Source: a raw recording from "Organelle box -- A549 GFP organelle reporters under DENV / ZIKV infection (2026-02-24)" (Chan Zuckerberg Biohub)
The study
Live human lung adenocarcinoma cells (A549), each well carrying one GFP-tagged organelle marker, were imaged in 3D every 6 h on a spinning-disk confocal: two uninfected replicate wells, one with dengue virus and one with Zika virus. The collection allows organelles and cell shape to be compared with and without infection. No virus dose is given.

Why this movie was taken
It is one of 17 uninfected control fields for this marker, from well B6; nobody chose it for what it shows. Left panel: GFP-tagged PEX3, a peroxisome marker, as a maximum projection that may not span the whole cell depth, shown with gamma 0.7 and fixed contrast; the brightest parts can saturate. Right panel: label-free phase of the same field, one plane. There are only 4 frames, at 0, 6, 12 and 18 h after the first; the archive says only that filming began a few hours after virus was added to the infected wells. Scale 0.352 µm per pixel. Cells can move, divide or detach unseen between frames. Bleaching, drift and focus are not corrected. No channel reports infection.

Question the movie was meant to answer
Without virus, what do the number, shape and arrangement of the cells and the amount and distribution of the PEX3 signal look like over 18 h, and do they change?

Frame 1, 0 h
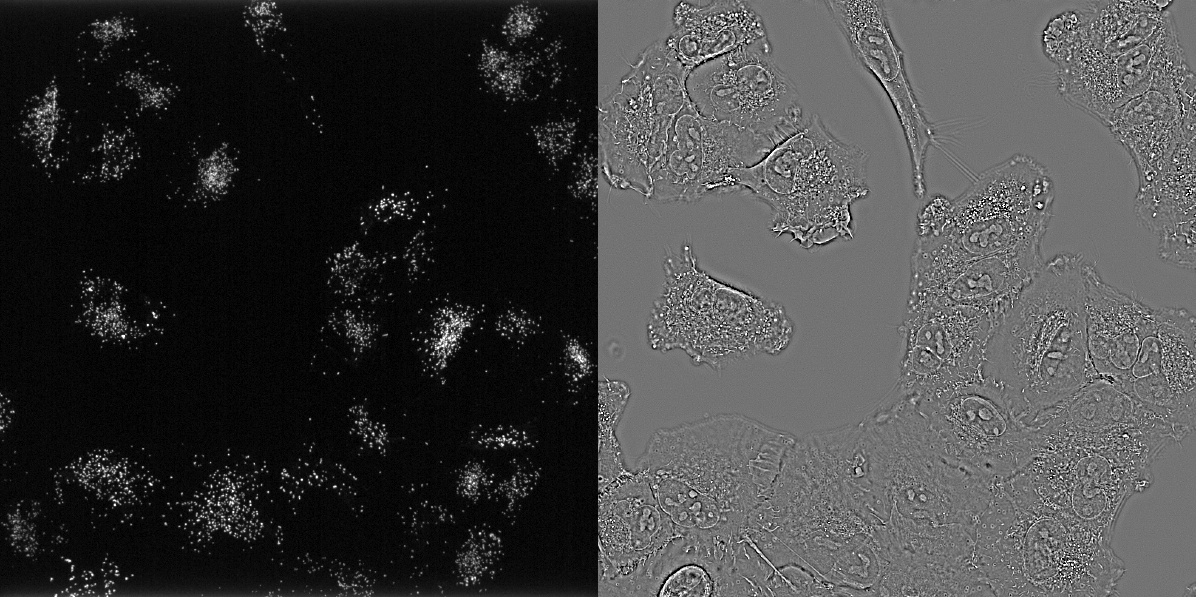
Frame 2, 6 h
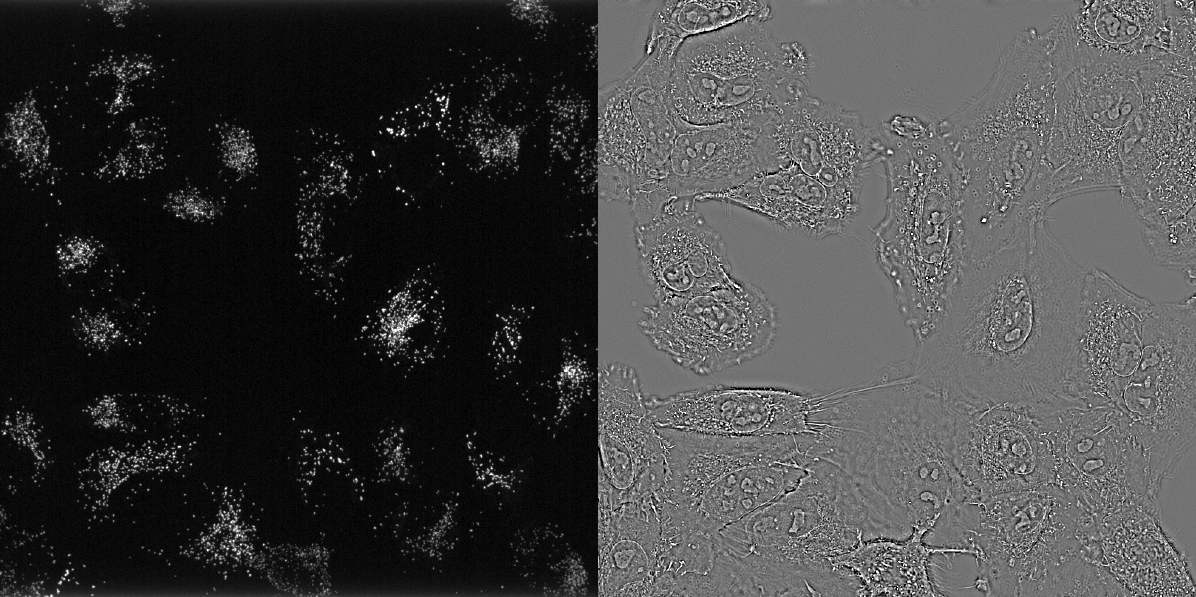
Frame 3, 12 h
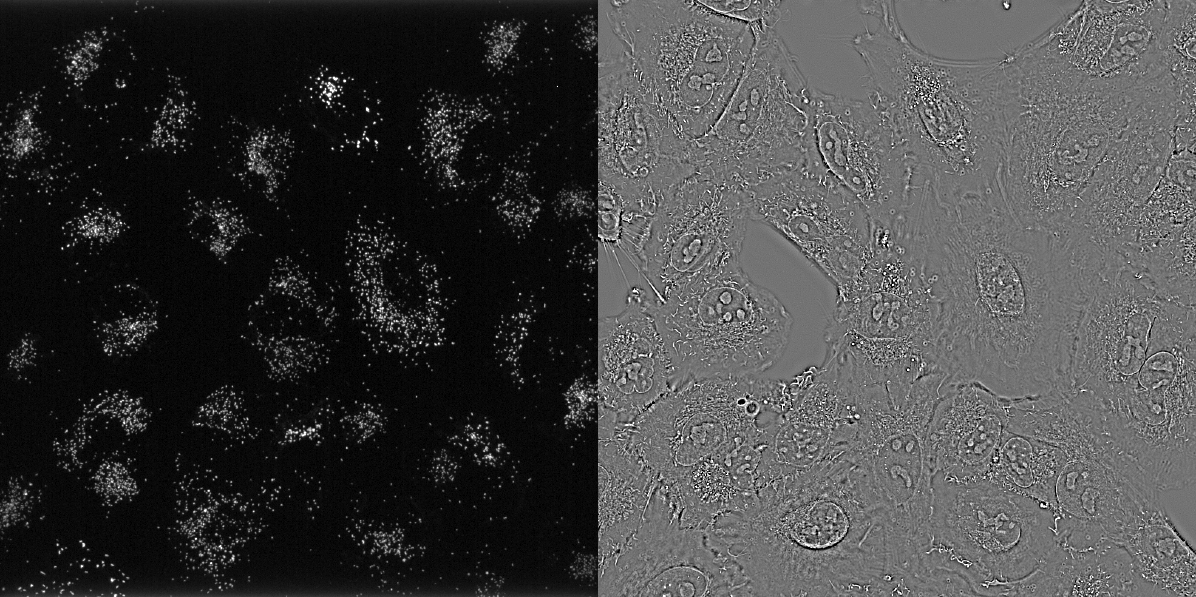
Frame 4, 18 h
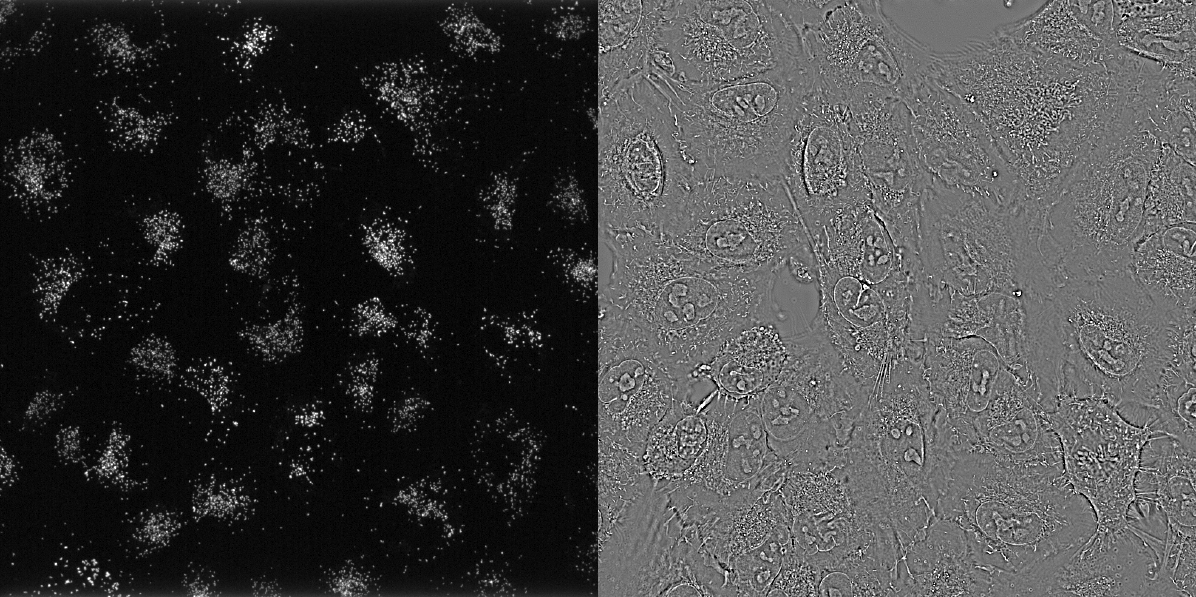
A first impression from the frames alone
A minority of cells holds few, large, bright PEX3 peroxisomes, a state that lasts for many hours. Frames: most cells carry many fine PEX3 puncta. A few instead have sparse, well-separated, brighter puncta, and some of these look elongated or clumped at 6 and 12 h. The pattern recurs in the lower-left corner throughout and in what is probably one moving cell from 0 to 12 h. Established: weak peroxisome fission (DRP1, MFF, FIS1 or PEX11B) gives fewer, longer peroxisomes, and tagged-PEX3 level can alter peroxisome number or clustering. Inference: cells may occupy semi-stable states that trade number against size, perhaps inherited by daughters. This would matter for infection work because fewer peroxisomes is also an expected viral effect. Uneven tag expression is the plainest alternative.

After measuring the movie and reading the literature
A few cells show fewer but brighter peroxisomes
In one uninfected lung cancer field, one cell (probably the same one from 0 to 18 h) shows GFP-PEX3 dots about twice as bright as its neighbours' and, at first, fewer of them, but such cells lie at the end of a smooth range and do not form a separate kind.

What is untested comes first: no stain, division tracking or unsaturated 3D data is available, so cause, true size and inheritance stay open.

The cell at the tip of the central island carries sparse bright puncta. Because crowding merges spots, I fitted only isolated ones. Their median amplitude is 0.94, 0.72, 0.72 and 0.78 at 0, 6, 12 and 18 h, about twice the 0.36-0.38 of the rest of each frame. Its count is low at 0 h (43, 11th percentile of 804 cell-frames) but drifts towards ordinary (52, then 60; median 68). 'Large' is barely supported and 'elongated' is not, for this cell. The corner cell is bright, wide and partly elongated at 0 h, but its median is ordinary by 18 h and the frame edge cuts and may blur it.

That this is one cell is inferred from displacement (27-34 µm per 6 h) and a granule-rich cell in phase. Across six movies, local brightness predicts later brightness at the same place: mean correlation 0.57 after 6 h and 0.46 after 18 h, against 0.24-0.26 between movies. One of six pairs in this movie (0.33) is within that baseline's spread, and focus or density of the field could contribute.

States that trade number against size are not supported. Few-and-bright holds for 5 of 111 cell-frames here, up to 3 of them one cell, and 38 of 804 in all, about the 40 expected by chance. Per-cell brightness is one hump, and number and brightness correlate weakly and positively (0.17), though the detection threshold favours that. Against my reading, smoothed neighbourhood data preferred two components, and in this movie few-and-bright outnumber many-and-bright, 5 to 2. All five other movies have such cell-frames, two of them only one.

The plainest account is continuous variation in PEX3-GFP per punctum. At 0 h, however, the tip cell's total is median, which simple overexpression does not explain, though clipping blunts the sum. Maximum projection and downscaling could lower counts; they should not double the brightness of isolated puncta, but better focus in a flat cell might add to it.

The nearest paper opened is PMC10874541, per-cell peroxisome spread in U-2OS. What is left is one A549 cell probably staying bright for 12-18 h. Uninfected cells already span this range, so few-and-bright peroxisomes alone should not be read as infection.

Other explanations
1. Stable few/large-peroxisome state (weak fission, inherited): about 10%. For: few, bright puncta with ordinary total at 0 h. Against: no separate class, no trade-off, few-and-bright cells no commoner than chance (38 seen, about 40 expected), no consistent elongation, tip-cell count rises after 0 h. Inheritance is untested: no division tracked.
2. High PEX3-GFP causing clustering or pexophagy: about 13%. For: faint haze in the tip cell at high gain (seen, not measured as distinct) and some clumps. Against: ordinary total at 0 h; PMC5560687 found more, not fewer, peroxisomes.
3. Autofluorescent lysosomes or lamellar bodies: about 5%. For: granule-rich phase. Against: puncta did not coincide with granules above shifted controls (z -1.3 to +0.9 unshifted; best of 25 shifts 1.8-2.4, as searching would give). Weak test: one phase plane.
4. Focus, projection, illumination or merging as the whole cause: about 10%. Maximum projection can hide stacked puncta and an incomplete depth can lose them, so 'fewer' could be partly made by it; it does not sum intensities, so it should not double brightness. Downscaling can merge close pairs; flat cells may be better focused. Against: isolated tip-cell puncta have minor width 0.53-0.58 against 0.54-0.55 px, but that is near the pixel limit. Illumination falls towards edges, the wrong way for the corner cell.

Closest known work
Nearest: PMC10874541 (opened, passages): single-cell peroxisome signal in tagged U-2OS plotted per cell against DNA content and tied to cell cycle. Same: spread between cells. Differs: other line and tag; passages read show no live tracking of a bright-few cell. Left as new: only the probable persistence of a bright-punctum cell over 12-18 h in live A549.
PMC4046565 (opened): per-cell peroxisome number in yeast, also with Pex3-mRFP; snapshots, number not brightness.
PMC5560687 (opened): PEX3 overexpression in mouse fibroblasts raises staining per peroxisome and number; matches bright, opposite for few.
PMC12238565 (opened): high Pex3 in yeast gives peroxisome clusters with lipid droplets; cites pexophagy on Pex3 overexpression in mammalian lines.
PMC9377713 (opened): MFF-deficient fibroblasts have hyper-elongated peroxisomes, unlike here.
PMC2633614 (opened): ordered mitotic partition gives daughters equal numbers; bears on inheritance only.
PMC6678468 (opened): Zika infection lowers mean peroxisome number, normalised to mock; not about uninfected outlier cells.

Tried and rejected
First segmentation split cells, so its sums were not relied on (it too gave weakly positive number-brightness rho, 0.18). Sparseness against brightness gave rho -0.38 to -0.55 (brighter where denser), which is against the trade-off but confounded by crowding and threshold. First box measurement mixed isolated and merged spots: tip-cell medians 2.4-3.4 overlapped bright many-puncta cells (2.1-3.4); replaced by isolated-spot fits, where those cells reach 0.50-0.59. Two-class neighbourhood brightness was favoured by 18 BIC units but not per cell. Phase coincidence was null in the tip cell; the only positives were weak (z 2.9 and 3.25 in two ordinary cells), so autofluorescence is not excluded. The 6 h automatic match failed. Not run: within-movie shuffled-position control, independent lineage tracking. Searches 19, 20, 23-25, 29, 30, 34, 35 gave no report of this pattern in A549.

